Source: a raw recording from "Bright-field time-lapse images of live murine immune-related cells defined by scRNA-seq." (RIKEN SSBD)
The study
The depositors filmed single live mouse cells without labels, then isolated each with an automated cell picker and profiled it by single-cell RNA sequencing, which gave its type. One set covers three cell lines (T cell, leukemia, hematopoietic progenitor), the other primary blood CD4+ T, CD8+ T and B cells.

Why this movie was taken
It is one of many single-cell recordings that pair a cell's appearance over time with its sequenced type. This cell was assigned to the leukemia line; the three lines were apparently imaged as a mixture (inferred from the file name). Greyscale bright field, one focal plane, Nikon Ti2-E, 20x objective; brightness is optical contrast and depends on focus, not a reporter. 30 frames, 1 min apart, 0 to 29 min. The 32 x 32 µm crop appears re-centred on the cell in each frame (inferred), so travel cannot be read and surroundings may shift; any other cell in view is of unknown type. Frames were enlarged 4x from 100 x 100 px (0.08 µm per pixel as shown), with one fixed contrast and no averaging. No treatment or control is recorded; medium, temperature and substrate are unknown.

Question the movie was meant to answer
What do the outline, size and internal texture of this cell look like over 29 min, and do they change?

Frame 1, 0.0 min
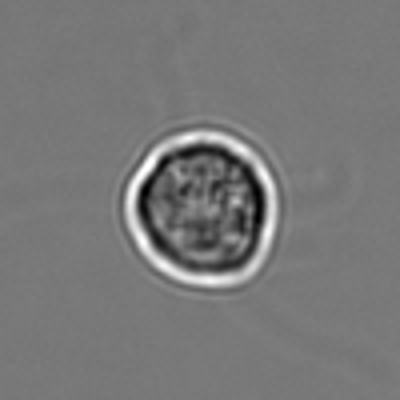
This is a single live mouse leukemia cell, an immortalised blood-lineage cell that normally grows in suspension. In cells of this kind a large nucleus fills most of the volume, wrapped by a thin cytoplasm of mitochondria, vesicles and ribosomes. Beneath the plasma membrane, an actin-myosin cortex under tension pulls a loosely attached cell toward a sphere, and local changes in cortical tension or membrane anchoring would produce flattening, blebs or ruffles. The movie asks how stable that form and internal organisation are over half an hour, before sequencing reads the cell's identity.

The cell now appears intact and rounded, about 11.4 µm across at its bright rim, with a continuous edge that suggests a sealed membrane. Its outline is slightly polygonal, with a blunt corner and a shallow indentation on the opposite side, so the cortex is probably not uniformly tensed. No bleb, uropod or lamellipodium is visible, but several faint, narrow bands reach outward from the cell, one for at least 11 µm and another beyond the field. They may be thin processes such as retraction fibres, which rounding HeLa cells leave behind on the substrate (PMC10165398), or marks on the dish. The interior is coarsely granular, with the strongest contrast along one flank, where organelles or vesicles may be crowded beside an off-centre nucleus, though no nuclear envelope can be traced. Nothing indicates division or death; one frame cannot exclude early stages of either.

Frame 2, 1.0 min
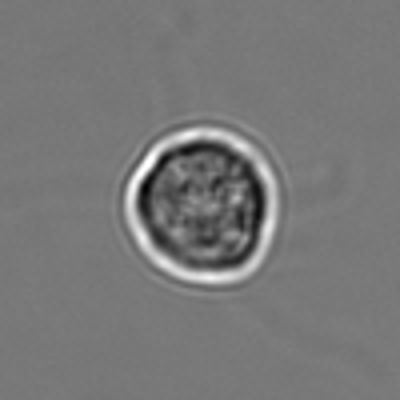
The cell holds its form over this minute: the flattened sides and blunt corner persist, its size does not measurably change, and no bleb or protrusion appears. In other animal cells, cortical actin turns over within about a minute, so this angular outline is probably being maintained as the cortex renews, or imposed by something stiffer beneath it such as the nucleus. A brief ruffle or bleb would more likely have changed shape by now.

The coarse granules along one flank also keep their places relative to the edge and to one another, so the cell has not noticeably rolled and its larger organelles are not mixing freely. Crowding and cytoskeletal anchoring probably confine them. Small differences in granule contrast could be local jostling, but a slight focus change would look the same, so they are not evidence of organelle transport.

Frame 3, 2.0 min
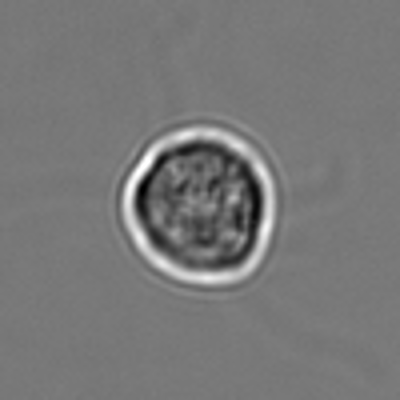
The cell again keeps its shape and size, so its angular form has now lasted two minutes. The flattened sides and blunt corner stay in the same places, and no bleb or ruffle has formed. This strengthens the case for a stable cortical or internal mechanical asymmetry over a passing contraction, though the frames cannot separate uneven cortical tension from a stiff nucleus pressing from within.

The larger granules also keep their arrangement: the cluster along the flank and the pair of dense patches nearer the centre remain recognisable and similarly spaced. The cell therefore shows no clear rolling or bulk cytoplasmic flow. Organelles can still be moving between these one-minute samples, but any net displacement is too small to separate from focus-dependent changes in texture. A dense patch near the centre looks slightly more distinct, which is too little to call a rearrangement.

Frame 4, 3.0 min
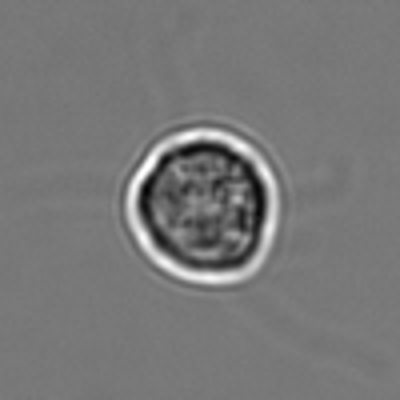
The cell again keeps its angular outline and size, with no bleb or ruffle, so whatever sets this form has now lasted three minutes. The bright-and-dark granule cluster along the flank keeps its place relative to the cell edge, which again argues against rolling or bulk flow.

Finer contents differ a little: the two dense patches near the centre keep their spacing but change shape, one becoming more compact and the other more drawn out, and a dense crescent near the base of the cell stands out more clearly. Small vesicles or mitochondria may be shifting locally within a crowded, largely fixed layout. A slight change in the cell's height relative to the focal plane could produce the same effect, and the somewhat stronger dark band just inside part of the edge fits that reading. Directed organelle transport is therefore not shown.

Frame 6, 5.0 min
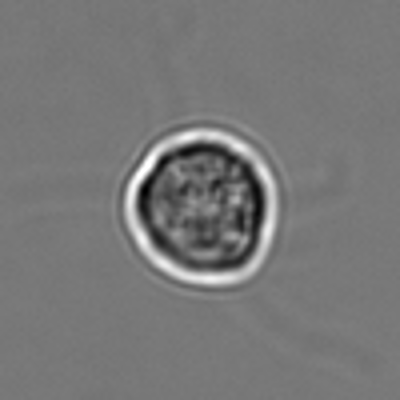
The cell body holds its mechanical state, but one of its thin processes is starting to shorten. The longest process, which leaves the cell beside the blunt corner, has drawn its tip back by about 0.6 µm between 3 and 5 min, and denser spots stand out at its tip and partway along it. A fixed substrate mark would not withdraw, so this band is probably part of the cell: a retraction fibre or similar membrane process whose distal attachment is slipping or letting go. Tension in the membrane could then pull it inward, although disassembly of actin inside it would look the same. The hooked process on the neighbouring side keeps its length, so a change of focus does not explain the shortening.

The cell's outline shows no matching change. The indentation opposite the blunt corner remains about 0.3-0.4 µm deep, as it has been from the start, and overall size is unchanged.

Inside, the flank granules and the paired central patches hold their layout, which again rules out obvious rolling or bulk flow. The dense crescent near the base, which had stood out at 3 min, now looks softer, so a small height change is more likely than organelle transport.

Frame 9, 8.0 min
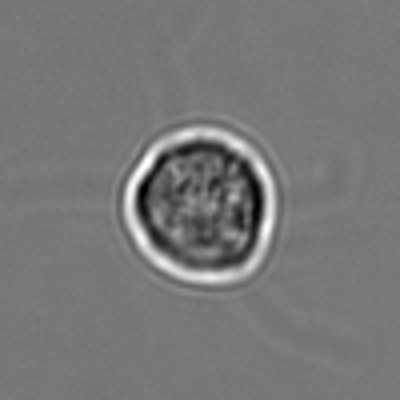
The cell is pulling in its longest process while the body itself stays still. The tip retreats by a further 1.7 µm or so between 5 and 8 min, most of it in the last minute, leaving roughly 9 µm outside the cell. At 7 min a dense knot forms partway along the process and is gone by 8 min, which suggests that membrane or cytoplasm bunched up as the process shortened. Release of successive adhesions along a tensed membrane process would give such stepwise shortening; in detaching HeLa cells, too, the adhesions that hold retraction fibres can slip (PMC10165398). Myosin-driven pulling is possible but is not reported here. Two processes, including the shortening one, have also gained contrast since the start, so they may be thickening or moving into focus.

The outline shows no corresponding change: the indentation has not deepened, no bleb or ruffle has formed, and overall size is constant. A small, lasting difference in cortical tension, or the shape of the nucleus beneath, probably sets this form.

The flank granules and paired central patches also keep their places. The patches look crisper by 8 min while the basal crescent and the dark band inside the lower edge weaken, which probably reflects a slight tilt or height change.

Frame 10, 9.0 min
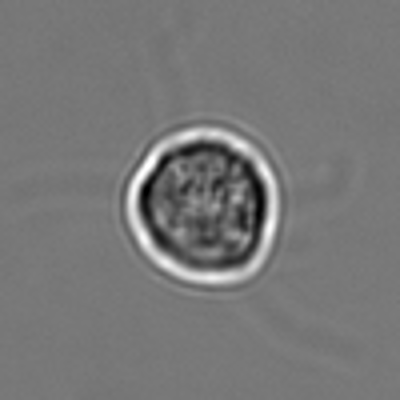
The cell is essentially unchanged over this minute, and its retracting process has stopped: the tip stays about 9 µm from the cell, probably held by a remaining attachment. The angular form, the shallow indentation and the overall size all persist, with no bleb, so the indentation still looks like a standing feature of the cortex or of what lies beneath it.

The interior is more informative here: the paired central patches, the flank granules and even many of the finer grains between them match almost one for one, keeping their spacing to each other and to the edge. This is unusually still. In three other rounded cells from this dataset, one of them of the same leukemia line, the granular pattern changes substantially within a minute, although some of that could be the cell turning over. Crowding and cytoskeletal anchoring could confine organelles here, but crowding alone would apply to those cells as well. Another possibility is that active, energy-driven stirring is low: Jurkat T cells depleted of ATP show reduced vesicle motion (PMC7514293). The cell may therefore be firmly anchored, quiescent, or damaged; bright field does not report its metabolism and cannot choose between these. Faster jostling that returns to the same place would be missed.

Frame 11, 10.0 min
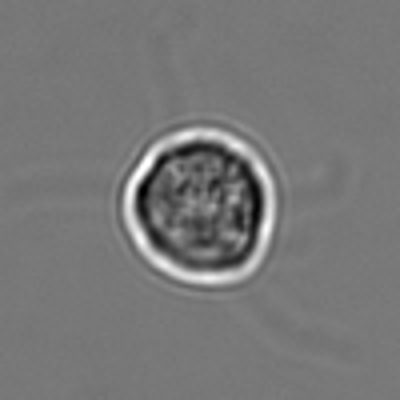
The cell did not visibly change over this minute. Its size, angular outline and shallow indentation all persist, and the flank granules, paired central patches and finer grains again match almost one for one; the cell's slight displacement in view is shared by its surroundings, so it is not migration.

A second close match in a row supports the view that the larger organelles are confined, probably by crowding and cytoskeletal anchoring, and that the cell is neither rolling nor tilting noticeably. Ten minutes also bears on its state: in other cells, execution-phase apoptosis typically brings vigorous blebbing or shrinkage within minutes, and anaphase brings elongation and furrowing. None of these is visible, so the cell is probably intact and in neither process, though early apoptosis or a mitotic stage before anaphase could still be missed without a DNA or membrane marker.

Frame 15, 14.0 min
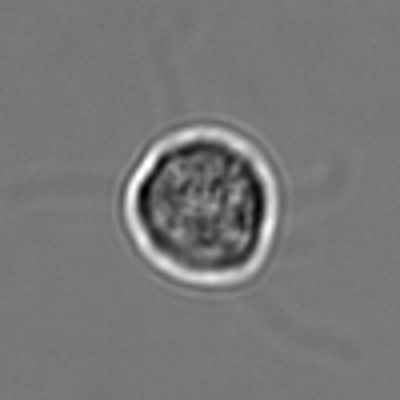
The cell keeps its form for another four minutes, with no sustained contraction, bleb, swelling or furrow. The shallow indentation and blunt corner persist, so this shape now looks like a stable mechanical state of the cortex or of what lies beneath it. The paired central patches and flank granules still hold their spacing. By 14 min the basal granules and the dark band inside the lower edge have softened slightly without moving, which a small height or focus change explains better than organelle loss or cortical thinning.

The thin processes are also at rest. The one that shortened earlier holds its tip about 9 µm from the cell, and the hooked one keeps its length and bend. The earlier withdrawal makes a cellular origin more likely than substrate marks, and processes that stay bent and motionless are probably fixed to the dish along their length. The faint background texture keeps its place relative to the cell as well, whereas in films of crawling cells from this dataset it does not persist from frame to frame. This cell is therefore not travelling measurably, and it is probably tethered to the dish rather than merely settled on it.

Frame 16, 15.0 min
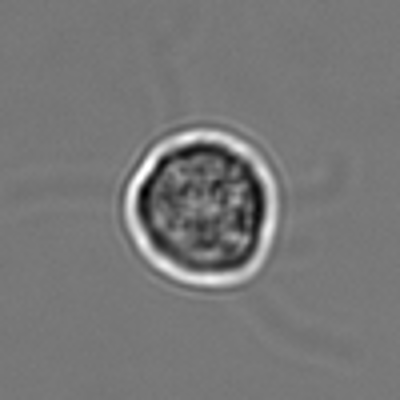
The cell is still holding its form at the halfway point, with no bleb, furrow, swelling or protrusion. The angular outline and shallow indentation persist, and the edge nearest the indentation differs by no more than the small shift of the whole cell in view, so the cortex shows no resolvable contraction.

Inside, the contrast that had softened by 14 min has partly returned. The dense basal crescent and the dark band inside the lower edge are clearer again, and one of the paired central patches looks more compact, while the flank granules keep their spacing. The return of the same structures in the same places supports the earlier reading that a small height or focus change had softened them, not organelle loss or cortical thinning. A small grain at the upper end of the flank cluster also stands out more; a vesicle could have shifted slightly in depth, but one frame cannot show that. The larger organelles probably remain confined.

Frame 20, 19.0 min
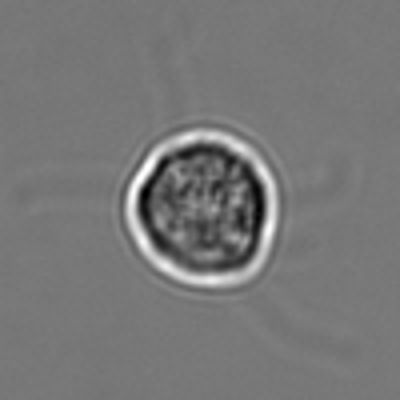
The cell body holds its shape and internal layout for another four minutes, while a second thin process begins to withdraw. This process had run out of the field; from 17 to 19 min a dense knob marks its end, and by 19 min the tip has entered view and drawn in by a few tenths of a micrometre. A knob at a retreating tip suggests membrane or cytoplasm collecting there as an attachment gives way. The process that shortened earlier, and the hooked one, keep their lengths, so release seems to occur fibre by fibre rather than as one contraction of the whole cell.

The angular outline, shallow indentation and size persist, with no bleb or furrow, so the cortex and whatever lies beneath it still show no net remodelling. The paired central patches and flank granules keep their spacing, and the grain at the upper end of the flank cluster is still in place, so its clearer appearance at 15 min does not mark ongoing vesicle movement. The dark band inside the edge is strongest at 16 min, softens at 17 and recovers at 18 without moving, which favours small focus or height changes over organelle rearrangement.

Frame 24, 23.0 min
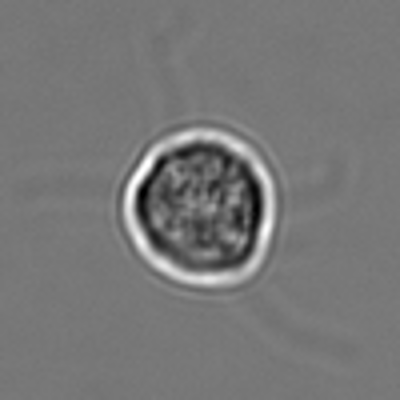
The cell is still maintaining the same form at 23 min, with the blunt corner, shallow indentation and overall size unchanged and no bleb or furrow. The angular shape may be actively maintained by the cortex or set by a stiff nucleus beneath; in a cell with so little internal motion, it may also simply be retained because the cortex is barely remodelling.

The second process completes a small withdrawal: its tip draws in by about another half micrometre by 20-21 min and then holds, about 8 µm from the cell, and the dense knob at its end disperses at 20 min. Slipping followed by renewed arrest is what a partly released, still anchored retraction fibre would do. The process that shortened first and the hooked one do not change length.

The paired central patches and flank granules keep their spacing, so the larger organelles remain confined. The dark band inside the edge and the flank granules strengthen at 22 min and soften again by 23 min without moving, which fits small focus or height changes better than cortical thickening or organelle rearrangement. A dark speck at the edge at 21 min lasts one frame and is probably a detector artefact, not a granule.

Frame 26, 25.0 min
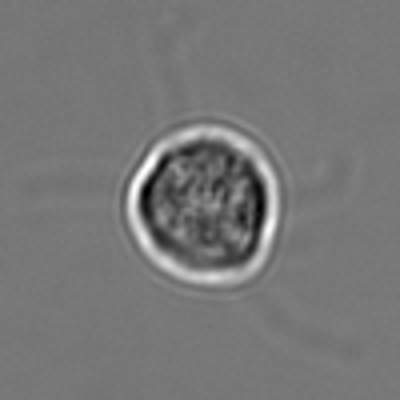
The cell keeps its mechanical state through 25 min. Its size, blunt corner and shallow indentation persist with no bleb, furrow or protrusion, so the cortex shows no net contraction or relaxation.

Its contents are nearly identical at 23 and 24 min, which again fits larger organelles confined by crowding and the cytoskeleton. By 25 min the granules along the flank and the dark band inside the upper and lower edges look softer, and the small grains are harder to separate, but the main patches keep their order and spacing. The edge is also slightly less crisp in places, and some of the faint external bands are weaker, so a small focus or height change is more likely than vesicle loss or cortical thinning. The cell's shift in view is roughly one original camera pixel, too small to count as crawling, especially in a re-centred crop.

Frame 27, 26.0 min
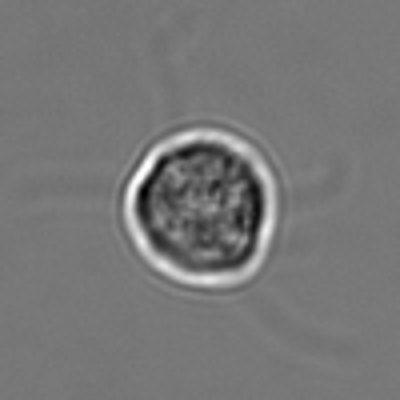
The cell did not visibly remodel over this minute. Its blunt corner, shallow indentation and flattened sides persist, its size is unchanged within about one camera pixel, and no bleb, furrow or protrusion appears, so cortical tension and whatever lies beneath it remain in balance.

The dark band inside the edge, which had softened at 25 min, recovers partly, mostly along the upper edge, while the central patches and flank granules keep their order and spacing. A partial return in the same places supports a passing focus or height change over cortical thinning or vesicle loss at 25 min. The larger organelles therefore still appear confined, although the finest grains differ too subtly to follow individually. The cell and its thin processes shift together slightly in view, so this is not crawling, and no process extends or retracts.

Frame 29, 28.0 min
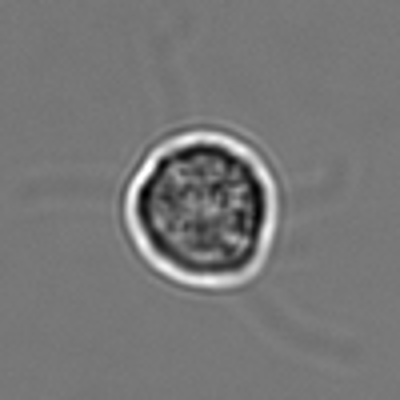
The cell keeps its angular form and size through 28 min, with no bleb, furrow or protrusion, so its mechanical balance still shows no net change. The dark band inside the edge strengthens slightly by 27 min, then becomes darker and broader around nearly the whole perimeter at 28 min, much as it did at 22 min. A thicker or more contracted cortex could in principle contribute, but in other animal cells a general rise in cortical tension tends to round the cell, and here the blunt corner, flattened sides and indentation all remain. Two of the thin processes gain contrast at 28 min without changing length, so a focus or height change is more likely.

The flank granules gain contrast at the same time, while they and the central patches keep their order and spacing. The larger organelles therefore still appear confined, and the sharper texture is not evidence of new vesicles or organelle clustering.

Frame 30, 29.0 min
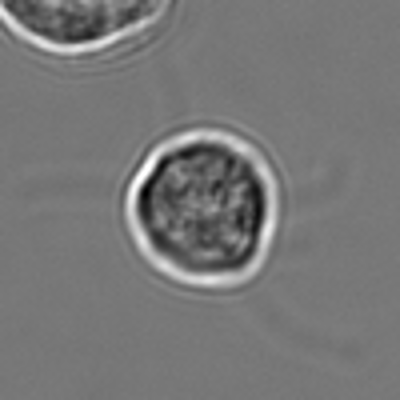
The leukemia cell ends the movie in the same form while a second cell arrives nearby. The neighbour was absent at 28 min and now reaches about 4 µm into view, leaving a gap of roughly 9.6 µm between the two rims. The background texture keeps its place, so the neighbour moved and the view did not shift. Motile leukocytes can crawl this fast, but drift, settling or a flow disturbance would also fit; one frame shows neither its path nor a clear leading edge, and its type is unknown.

The neighbour comes to lie beside the outer part of one of our cell's thin processes. Its own bright fringes cover that part, so contact can be neither shown nor excluded. The inner part of the process stays in place, and so do the other processes.

The cell body shows no response within this frame: its blunt corner, indentation and size persist. If flow carried the newcomer, it did not visibly displace or roll our cell, which fits some anchorage to the dish. The dark inner band and flank granules soften again in place, supporting a focus change over cortical contraction at 28 min. Over 29 min, the cell body kept a stable outline and a nearly fixed organelle layout, while two of its thin processes shortened and stopped.

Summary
A leukemia cell holds its shape through an actin-myosin cortex around a large nucleus, with organelles packed into the remaining cytoplasm. Those structures are known from related cells; without labels, the movie shows only their mechanical outcome. From 0 to 29 min the cell body stayed about 11.4 µm across, with the same blunt corner, flattened sides and shallow indentation, all present from the start. It did not travel measurably, and no bleb, furrow or swelling appeared. The active part was its periphery: several thin processes radiate from the cell, and two of them shortened. The longest drew back about 2.5 µm, mainly between 4 and 8 min, with a dense knot along it at 7 min, and then stopped at about 9 µm. A second acquired a dense tip at 17-19 min, drew in by up to about 1 µm by 21 min and held. They are probably retraction fibres slipping on the dish. Flank granules and central patches kept their spacing throughout. Granule and inner-edge contrast changed reversibly (softest at 14, 17, 20, 25, 26 and 29 min; strongest at 0, 3, 11, 16, 22 and 28), probably from focus or height changes. At 29 min a neighbour arrived about 9.6 µm away, without visible response.

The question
The movie answers the question for outline and size: the body is rounded but slightly angular, and neither changes beyond a few hundredths of a micrometre in mean radius. The thin processes do change. Texture is coarsely granular throughout and its main patches keep their places. Matched for focus, the interior drifts only slowly over 29 min, which could be slight tilt or slow organelle movement. This stability is not typical of the few other cells compared. Of three other leukemia-line cells, two crawl and change shape every minute, and the third stays mostly round but rearranges its granules. Bright field does not reveal this cell's metabolism or signalling.

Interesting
1. The thin processes are probably cellular: two shortened, and two crawling leukemia-line cells in the dataset show similar narrow bands trailing from them. The cell may have been spread or moving before it rounded up, as HeLa cells leave retraction fibres on rounding (PMC10165398). Confidence in the shortening is high, in the fibre identity moderate, in the history low. A membrane dye and adhesion label would test it; earlier imaging would show whether the cell crawled.

2. The interior is nearly frozen. After alignment, its texture correlates at 0.92-0.98 between minutes, against about 0.1-0.6 in three rounded cells of the set. Strong anchoring could do this, but so could low energy, dormancy or cell damage; ATP depletion reduces vesicle motion in Jurkat cells (PMC7514293). The stillness is well supported, the cause is not. A viability dye, a mitochondrial potential dye and second-scale imaging would separate these.

3. The neighbour advanced about 4 µm into view within one minute, ending beside one of the processes, and its visible part is already wider than our cell. It may be a larger or spread, motile cell, or may have drifted in. Confidence in active crawling is low. Wider, faster imaging with passive beads would separate crawling from flow and show whether it touches the process.

